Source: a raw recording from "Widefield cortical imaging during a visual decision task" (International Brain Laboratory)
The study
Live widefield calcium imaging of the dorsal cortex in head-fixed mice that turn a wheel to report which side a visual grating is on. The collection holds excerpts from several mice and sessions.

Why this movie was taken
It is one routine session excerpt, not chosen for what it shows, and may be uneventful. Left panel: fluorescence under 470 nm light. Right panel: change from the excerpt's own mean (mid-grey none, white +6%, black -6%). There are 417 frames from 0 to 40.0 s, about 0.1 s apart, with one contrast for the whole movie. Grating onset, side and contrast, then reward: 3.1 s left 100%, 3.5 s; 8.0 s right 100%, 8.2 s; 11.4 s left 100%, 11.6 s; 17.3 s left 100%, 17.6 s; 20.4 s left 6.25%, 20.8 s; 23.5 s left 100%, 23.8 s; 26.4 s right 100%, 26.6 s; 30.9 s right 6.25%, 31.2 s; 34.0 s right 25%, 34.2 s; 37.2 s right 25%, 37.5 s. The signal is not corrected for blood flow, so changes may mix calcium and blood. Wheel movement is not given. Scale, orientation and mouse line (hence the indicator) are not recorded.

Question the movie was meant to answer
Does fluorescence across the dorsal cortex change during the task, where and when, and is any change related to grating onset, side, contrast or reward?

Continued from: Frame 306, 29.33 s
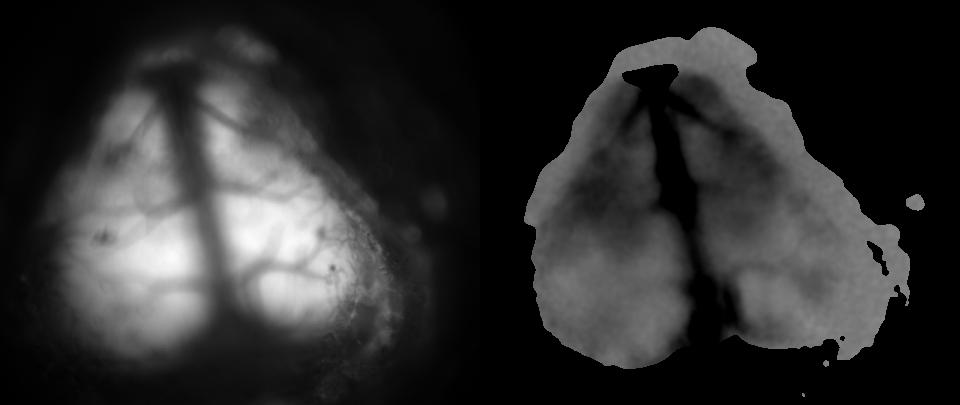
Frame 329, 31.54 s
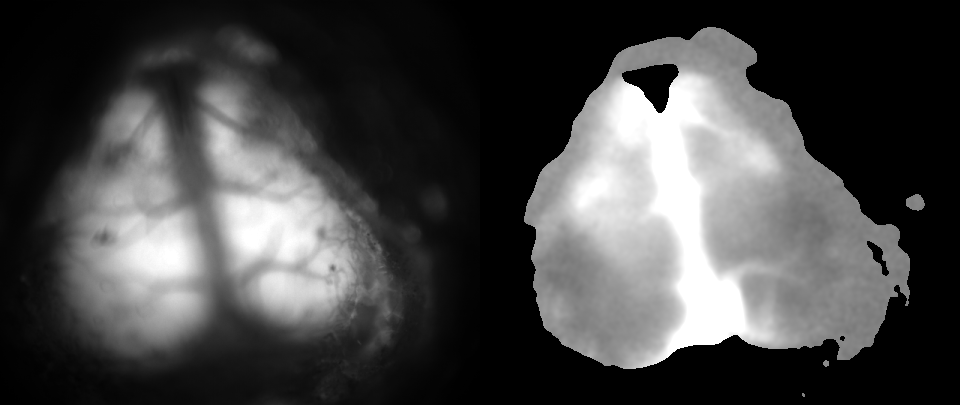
Sensorimotor cortex breaks out of its trough into a paired burst well before the grating, then quiets and fires again after the trial. The sinus and tributaries flip bright at 29.52 s, frontal cortex brightens with them, and the vessels stay bright for about 0.5 s; the anterolateral patches peak near 29.9 s and persist in both hemispheres at 30.10 s although the sinus is already slightly below its mean, favouring neuronal calcium. Movement probably drove both, more than 3 s after the last reward.

This weakens my reading of the 29.33 s trough as the hold leading directly into the trial. The mouse may have moved too early and delayed the grating, since this task restarts the quiet period when the wheel moves (PMC8137147).

A shallower trough and dark sinus follow by 30.77 s. Lateral cortex in one hemisphere is raised then, before the right 6.25% grating, so vision cannot explain it. At 31.15 s, 0.25 s after onset, probable visual cortex shows no clear focal response. By 31.54 s, 0.3 s after reward, paired anterolateral patches return, probably with wheel turning or licking, but the bright sinus and frontal veins cloud their size.

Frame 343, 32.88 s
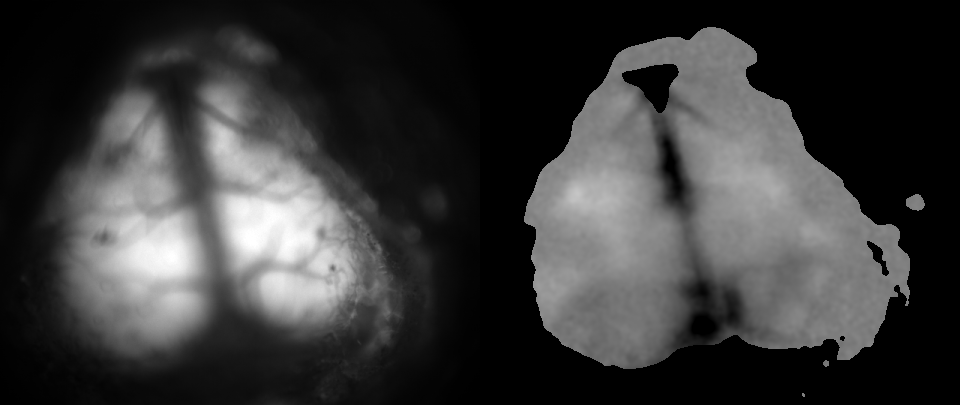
Sensorimotor cortex fires a second paired burst after the trial, separated from the first by a brief pause. The first fades unevenly: one anterolateral patch is still strong at 31.73 s while its partner weakens, and both are nearly gone by 32.02 s although the sinus stays bright. This supports a neuronal part to the 31.54 s signal that I could not size then. The sinus returns to near its mean within 0.2 s, probably as pressure or depth resets after movement.

At 32.40 s, 1.2 s after reward, both patches return with the sinus slightly dark, so calcium is their likeliest source. The timing resembles the 22.21 and 25.19 s bursts and fits repeated licking or forelimb use. They decay over about 0.5 s as the sinus darkens strongly.

The sites remain slightly raised at 32.88 s, 1.3 s after the first burst, so no blood-driven trough is evident yet, though the second burst could mask one. Probable visual cortex shows no clear focal response to the faint grating.

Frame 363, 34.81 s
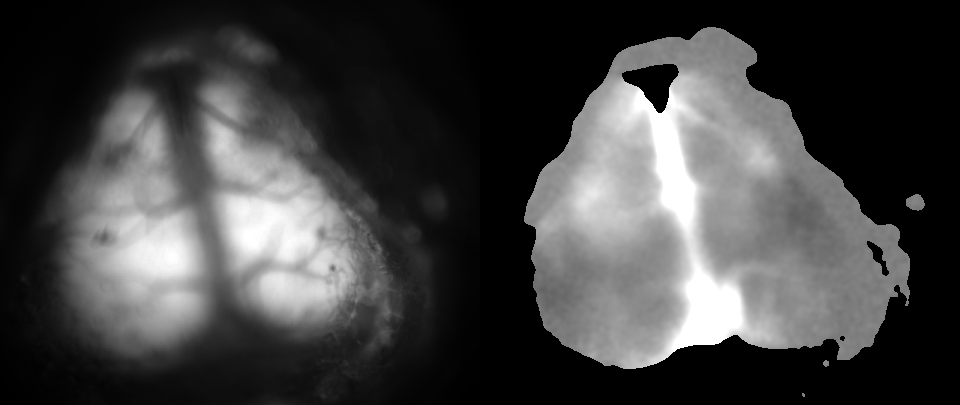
Sensorimotor cortex drops abruptly into another paired pre-trial trough, then re-engages as the trial unfolds. The anterolateral areas are near or slightly below their mean at 33.17 s but deeply dimmed in both hemispheres by 33.56 s, and lowest near 33.85 s. This starts about 1 s after the 32.5 s burst at the same sites, so blood called in by that burst could contribute, alongside falling calcium during quiet holding and the darkening sinus.

Recovery is under way by 34.13 s, 0.13 s after the right 25% grating and before reward. That is early for a visually guided turn and fast for blood clearance, so anticipation, the task's onset tone or an optical shift may contribute. By 34.33 s the sinus and tributaries flip bright; at 34.81 s one anterolateral patch sharpens as the tributaries fade, favouring calcium from wheel turning or licking.

A lateral spot behind one trough is present by 33.85 s, before the grating, and blends into the wider brightening of that side by 34.42 s, so it did not begin as a grating response. Probable visual cortex shows no clear focal brightening to this right grating, unlike the two full-contrast right gratings.

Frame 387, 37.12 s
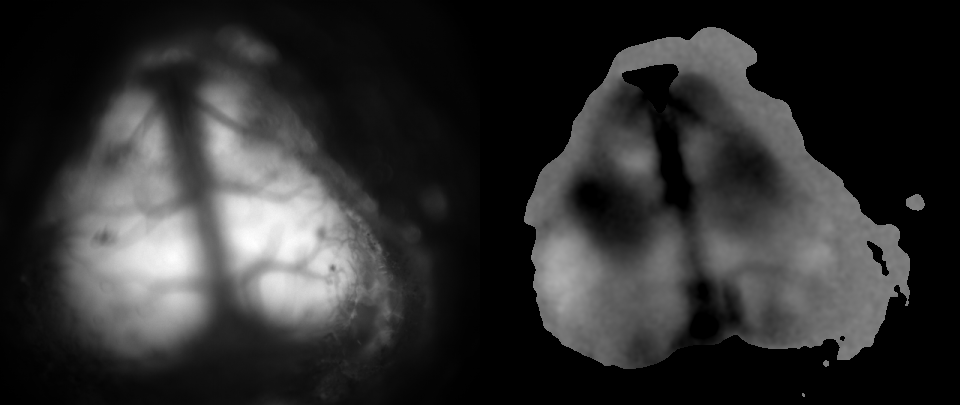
Sensorimotor cortex fires a lopsided paired burst after the trial, then sinks into a trough that roughly mirrors it. One anterolateral patch sharpens by 35.19 s and is broad and strong at 35.58 s, 1.4 s after reward, with a weaker partner opposite. The sinus has already fallen slightly below its mean, so calcium is the likeliest source, perhaps from licking or forelimb use as after earlier rewards. By 35.96 s only diffuse medial activity remains on both sides.

Dimming starts at the stronger burst site by 36.35 s, about 1.2 s after that patch sharpened, and the opposite site follows, clear by 37.12 s. This match in place, strength and delay supports blood called in by the burst more than most earlier troughs did, though quiet holding may add to it.

The broader dimming at 36.73 s, with the darkest sinus, probably reflects shared blood or depth change. As it partly lifts at 37.12 s, a medial frontal spot and lateral cortex behind the trough stand out, possibly whisker-related and too early for the 37.2 s grating.

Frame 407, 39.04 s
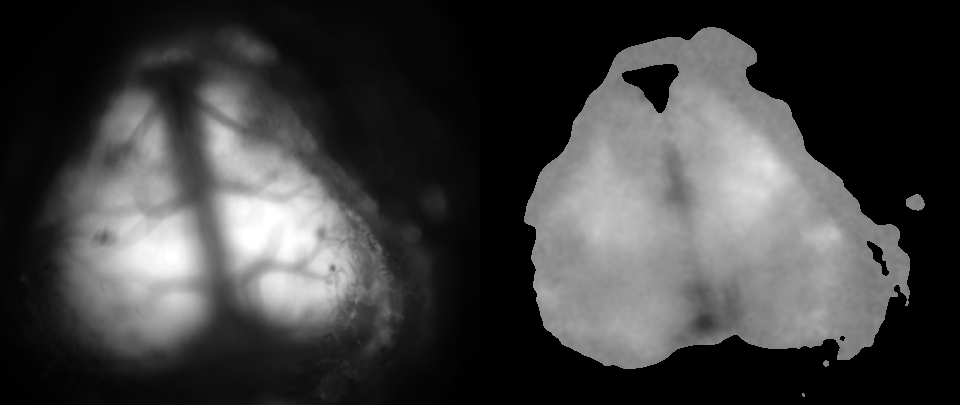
Sensorimotor cortex climbs out of its trough as the trial begins, then builds toward another delayed burst. Both anterolateral troughs are much shallower by 37.40 s, 0.2 s after the right 25% grating and before reward. Blood rarely clears that fast, so this weakens my preference for burst-driven blood at 37.12 s; the sinus lightens too, so returning calcium and a shared optical shift probably both contribute.

By 37.79 s the sinus and tributaries flip bright, probably with movement. As they fade, weak anterolateral signals outlast them, and a small spot remains in the hemisphere with the shallower trough at 38.75 s, when the sinus is already below its mean. By 39.04 s, 1.5 s after reward, anterolateral cortex brightens broadly on both sides, more strongly around that spot, which fits neuronal calcium from licking or forelimb use, as after earlier rewards.

Probable visual cortex shows no clear focal grating response; posterolateral cortex instead dims in one hemisphere by 38.08-38.37 s, through falling calcium or arriving blood.

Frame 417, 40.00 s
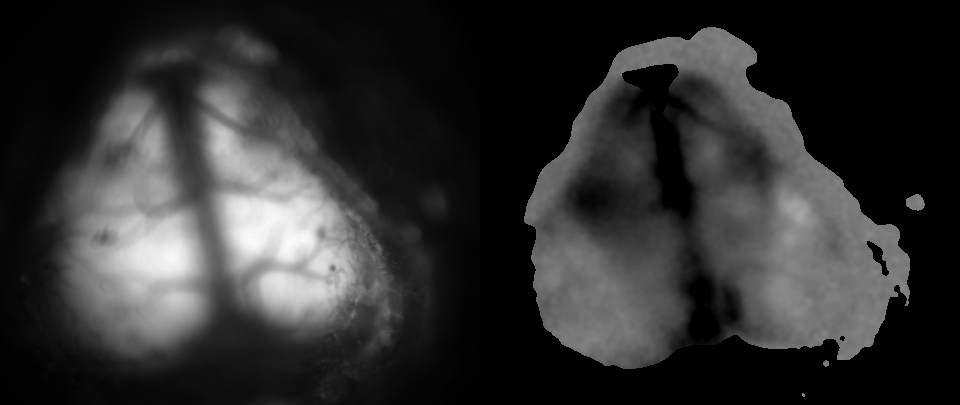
Sensorimotor cortex ends its delayed burst within about 0.3 s and sinks into another paired trough. The broad anterolateral brightening is nearly gone by 39.33 s, leaving a compact lateral spot, just behind the stronger burst site, that lasts until 39.52 s. Dimming starts in the opposite hemisphere by 39.52 s, reaches both by 39.71 s and deepens through 40.00 s.

The trough is deeper on the side where the burst was weaker and begins only about 0.5 s after it, so blood called in by that burst is a poor main explanation. Falling calcium as the mouse settles before another trial fits better, although none is listed here. The sinus and frontal tributaries darken steadily too, so venous filling or a depth change probably adds to it; lateral margins stay near their mean, arguing against a lamp change.

By 40.00 s the lateral spot returns while the veins are darkest, favouring neuronal calcium, possibly from whisking.

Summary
Active cortical neurons brighten the calcium indicator, while absorbing blood and small brain shifts change the same light. Over 40 s, sensorimotor cortex alternated between anterolateral troughs and bursts. Troughs preceded gratings (8.08, 11.15, 17.31, 20.4, 23.56, 26.25, 33.85 s), fitting quiet holding; in other mice orofacial sensorimotor cortex is suppressed while a lick is withheld (PMC8285666). One trough ended without a listed trial (29.33 s), another began after the last (40.00 s).

The troughs lifted around reward and anterolateral patches brightened, probably with wheel turning or licking. A second, often weaker burst followed each reward by about 1.2-1.9 s, clearest at 9.62, 13.46, 22.12, 32.5, 35.58 and 38.94 s. Patches that outlasted the sinus brightening are the best evidence of sensorimotor calcium.

The sinus flipped bright on all ten trials and briefly outside them (1.35, 6.44, 15.96, 29.52 s). The image shifts by less than 0.2 pixel, so sideways motion is not the cause; venous emptying, pressure or depth change with movement fits.

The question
Yes, in part. The largest changes, along the sinus and in anterolateral cortex, begin 0.13-0.36 s after every grating at any contrast or side, sometimes before reward (20.67 s). They track the trial, but onset cue, wheel turning and reward lie too close to separate, and similar untriggered events occur.

Probable visual cortex depends on side. Left 100% gratings raised the same posterolateral spot (3.37-3.46, 11.54, 17.60 s; weakly 23.75 s); right 100% gratings raised posterior cortex of the other hemisphere (8.17, 26.63 s). The first two began before the vessels flipped, and the first clearly before reward. Comparing hemispheres 0.3-0.4 s after onset, all four left 100% trials favoured one side and all four right 25-100% trials the other, though the 25% ones only slightly. The same sign held in all 17 such trials of three other sessions of this mouse, where contrasts of 12.5% or less did not separate. This fits contralateral visual cortex and a contrast effect. Wheel direction follows side on correct trials, but other mice show no left-right choice signal before movement (PMC8324299). Some trials had raised posterior cortex beforehand (11.35, 20.38 s).

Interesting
1. The sinus stays bright 0.9-1.4 s after each reward but 0.1-0.8 s in untriggered swings. In other sessions of this mouse, six of seven error trials gave only 0.2-0.4 s, against a median of 1.06 s for 35 rewarded trials including these ten. The long phase therefore goes with reward, probably licking and swallowing. I am confident of the pattern, unsure of the mechanism: in GFP mice, movement changes fluorescence through blood vessels alone (PMC12119086). Lick video and a 405 nm channel would test it.

2. The second sensorimotor burst was absent at that delay after the same six errors. It could be continued licking, or the end of the trial, since the grating leaves 1 s after a correct choice (PMC8137147). Calcium probably contributes, because the sinus is often near its mean; the cause is a guess. Varying the display time, or omitting reward, would separate these.

3. Lateral and medial frontal spots brightened together at 15.3-15.5 and 28.2 s. This could be linked whisker somatosensory and motor cortex. My confidence is low to moderate, from two events and no atlas. Whisker video, passive whisker mapping and atlas alignment would test it.

